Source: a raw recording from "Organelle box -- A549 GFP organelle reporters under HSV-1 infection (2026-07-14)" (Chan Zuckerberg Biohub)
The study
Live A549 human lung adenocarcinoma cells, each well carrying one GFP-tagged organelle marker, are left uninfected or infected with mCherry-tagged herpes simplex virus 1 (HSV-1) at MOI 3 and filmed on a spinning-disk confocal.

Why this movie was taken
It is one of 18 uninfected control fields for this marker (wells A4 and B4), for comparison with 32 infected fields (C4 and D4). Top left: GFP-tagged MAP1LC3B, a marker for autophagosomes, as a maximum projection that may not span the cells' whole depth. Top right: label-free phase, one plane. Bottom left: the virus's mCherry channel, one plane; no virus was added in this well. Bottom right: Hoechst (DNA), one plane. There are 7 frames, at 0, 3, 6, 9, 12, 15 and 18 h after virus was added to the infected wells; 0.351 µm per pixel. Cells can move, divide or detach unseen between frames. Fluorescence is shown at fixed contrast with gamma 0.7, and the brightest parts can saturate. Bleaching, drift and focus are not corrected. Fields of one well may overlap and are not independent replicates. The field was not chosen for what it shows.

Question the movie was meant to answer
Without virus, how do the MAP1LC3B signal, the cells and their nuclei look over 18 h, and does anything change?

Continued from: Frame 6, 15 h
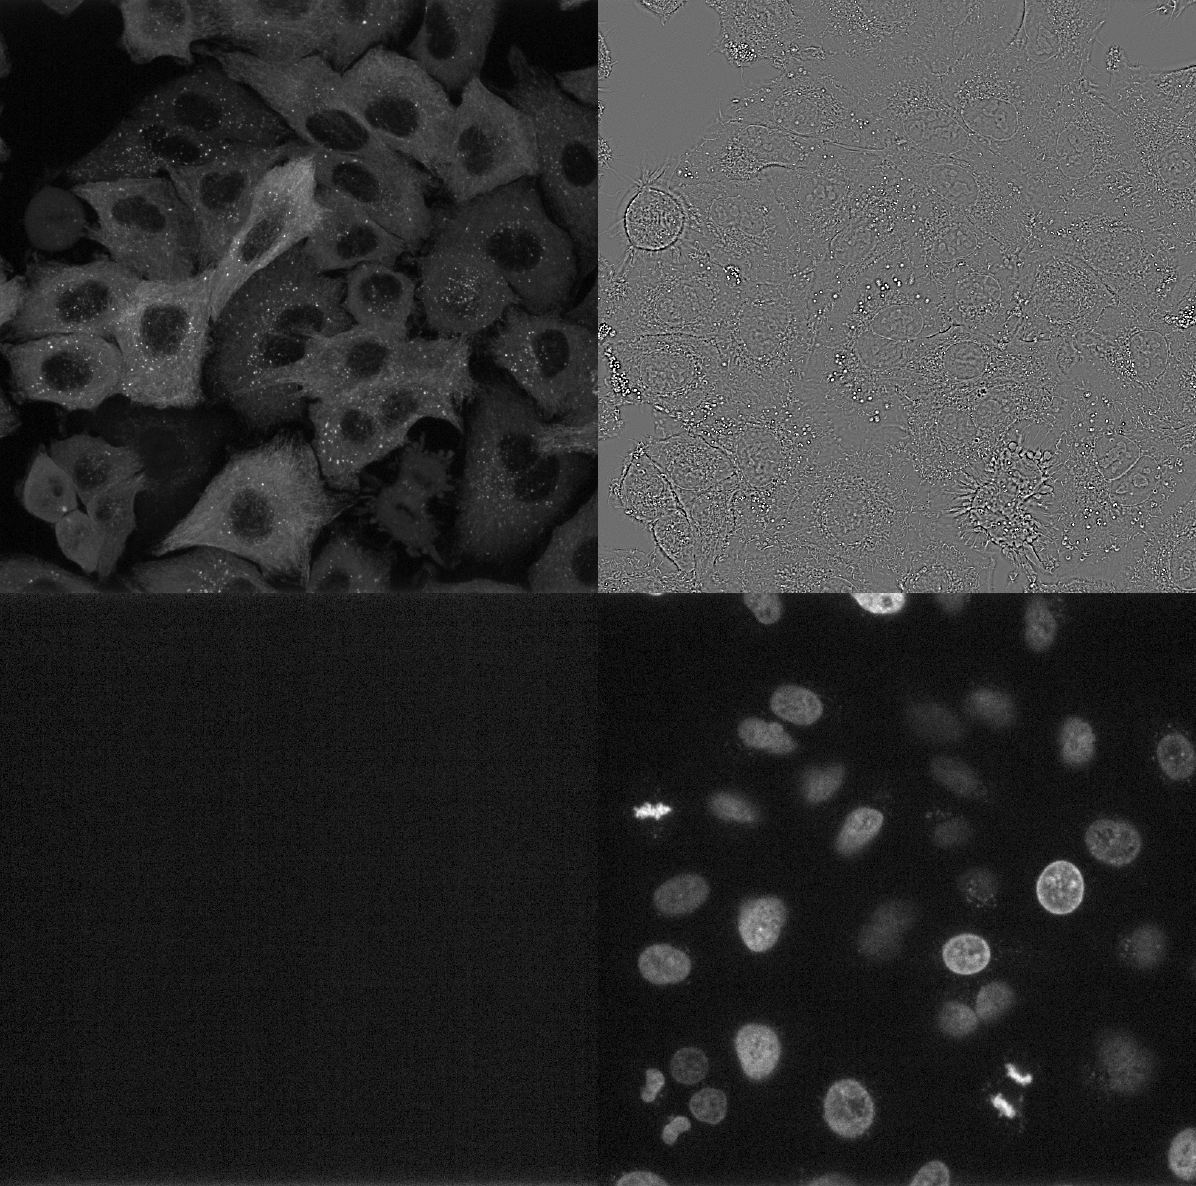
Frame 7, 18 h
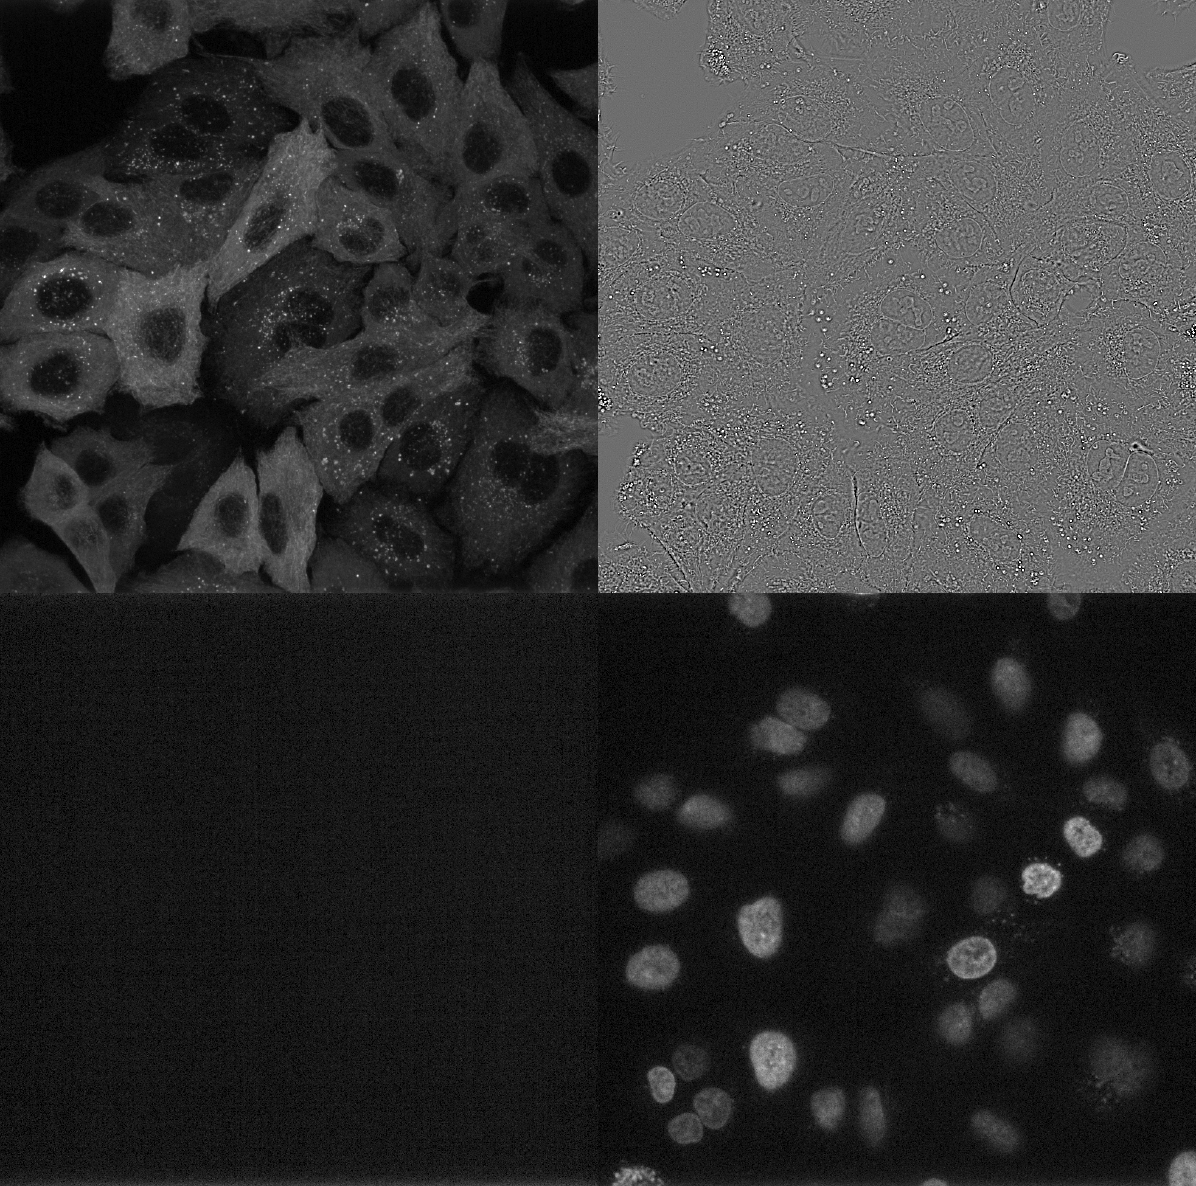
Both mitoses seen at 15 h finished in ordinary division. The left-edge metaphase cell is now two flattened cells with dim interphase nuclei and still few MAP1LC3B puncta. The lower-right anaphase cell has become two spread daughters, each with many puncta around its nucleus; this fits autophagosome formation resuming after mitosis, although flattening also makes puncta easier to see. The two outcomes suggest that puncta after division depend on the cell as well as on cell-cycle stage.

At least three more cells divided between frames: the lower-central cell and two neighbours right of centre. One of those two had a rimmed nucleus at 15 h; its daughters' nuclei are small, bright and lobed, as in early G1 while chromatin decondenses. The lower-left daughters' lobed nuclei have rounded out similarly. A bottom-left nucleus has become bright and granular, possibly entering prophase.

The large cell left of centre still holds two nuclei, which strengthens failed cytokinesis, and its puncta cluster beside them. The lower-right cell likewise keeps two pressed nuclei with puncta to one side. Puncta have also brightened around the nucleus of the upper granular left-hand cell. Over 18 h, these uninfected cells kept proliferating. Puncta density fell early and partly recovered, from about 39 to 27 and then 33 per 1,000 µm² of cell, while individual cells gained and lost puncta out of step. mCherry stayed blank.

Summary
MAP1LC3B moves between a soluble cytosolic pool and autophagosome membranes, so puncta show the balance between autophagosome formation and clearance. In these uninfected A549 cells, puncta were present throughout, but their number, size and position changed cell by cell. Large puncta in two cells at 3 h had given way to smaller or dimmer ones by 6 h, puncta gathered beside one nucleus at 9 h, and they ringed the upper left-hand granular cell's nucleus at 18 h. Over the field, puncta density fell by about 30% from 0 to 3 h, then partly recovered by 18 h.

Meanwhile the cells spread from about 51% to 71% of the field and kept cycling. About fourteen divisions gave separate daughters, starting with a telophase pair at 0 h; most fell between frames. Chromatin looked prophase-like at 9 h, and metaphase and anaphase were caught at 15 h, both resolved into daughters by 18 h. Two further mitoses, left of centre and at lower right, ended with two nuclei in what looks like one cell. Nuclei in the field rose from roughly 34 to about 45, including those cut by its edges.

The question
Without virus, MAP1LC3B stays mostly diffuse with scattered puncta. Puncta density is highest at 0 h (about 39 per 1,000 µm² of cell), dips to 27 at 3 to 6 h and ends at 33. The dip partly reflects cells spreading over more area. Another field of this well shows the same early fall, and one from the other control well shows a smaller, later one, so drift of this size occurs without virus. Confluence, cell-cycle stage and individual puncta loads also change. Most nuclei remain intact interphase ovals, apart from mitotic and early post-mitotic forms and a few lobed or paired nuclei. I see no clear cell death, and mCherry stays at background.

The movie answers the question clearly for cell appearance and continued proliferation (0, 9, 15 and 18 h), but only partly for autophagy. It cannot separate formation from clearance, 3 h gaps miss turnover, and uncorrected bleaching and focus limit brightness comparisons. It is one field, so it shows no infection effect by itself.

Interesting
1. Two cells may have failed cytokinesis. The lower-right cell had prophase-like chromatin at 9 h, and from 12 to 18 h phase outlines two nuclei pressed together in one broad cell. The left-of-centre cell looked like two bodies at 12 h but one cell with two touching nuclei at 15 and 18 h, as if cytokinesis reversed. Polyploidy could follow. Confidence is fairly high for the first and moderate for the second, since overlapping daughters could look alike. Membrane-labelled z-stacks every 5 minutes would test it.

2. MAP1LC3B puncta were sparse in both mitotic cells at 15 h, then surrounded the nuclei in the anaphase cell's daughters at 18 h; the metaphase cell had few before mitosis and its daughters still had few. Autophagosome formation is known to be repressed in mitosis, but LC3 puncta are a poor readout of this because they can outlast their formation by about 30 minutes (PMC7138195). Confidence that this movie shows it is low. Short-lived markers such as ATG13 or WIPI2, imaged through full depth, would test it.

3. Diffuse MAP1LC3B has a fine fibrous texture in many spread cells, clearest in the lower-central cell from 0 to 15 h, and in control cells of the other well. This could reflect association with microtubules: LC3 was originally co-purified with microtubule-associated proteins (PMC4646605), and MAP1S links it to them (PMC3778712). Surface ruffles could contribute. Confidence is moderate. Tubulin co-labelling, nocodazole and a lipidation-deficient G120A mutant would help distinguish these.

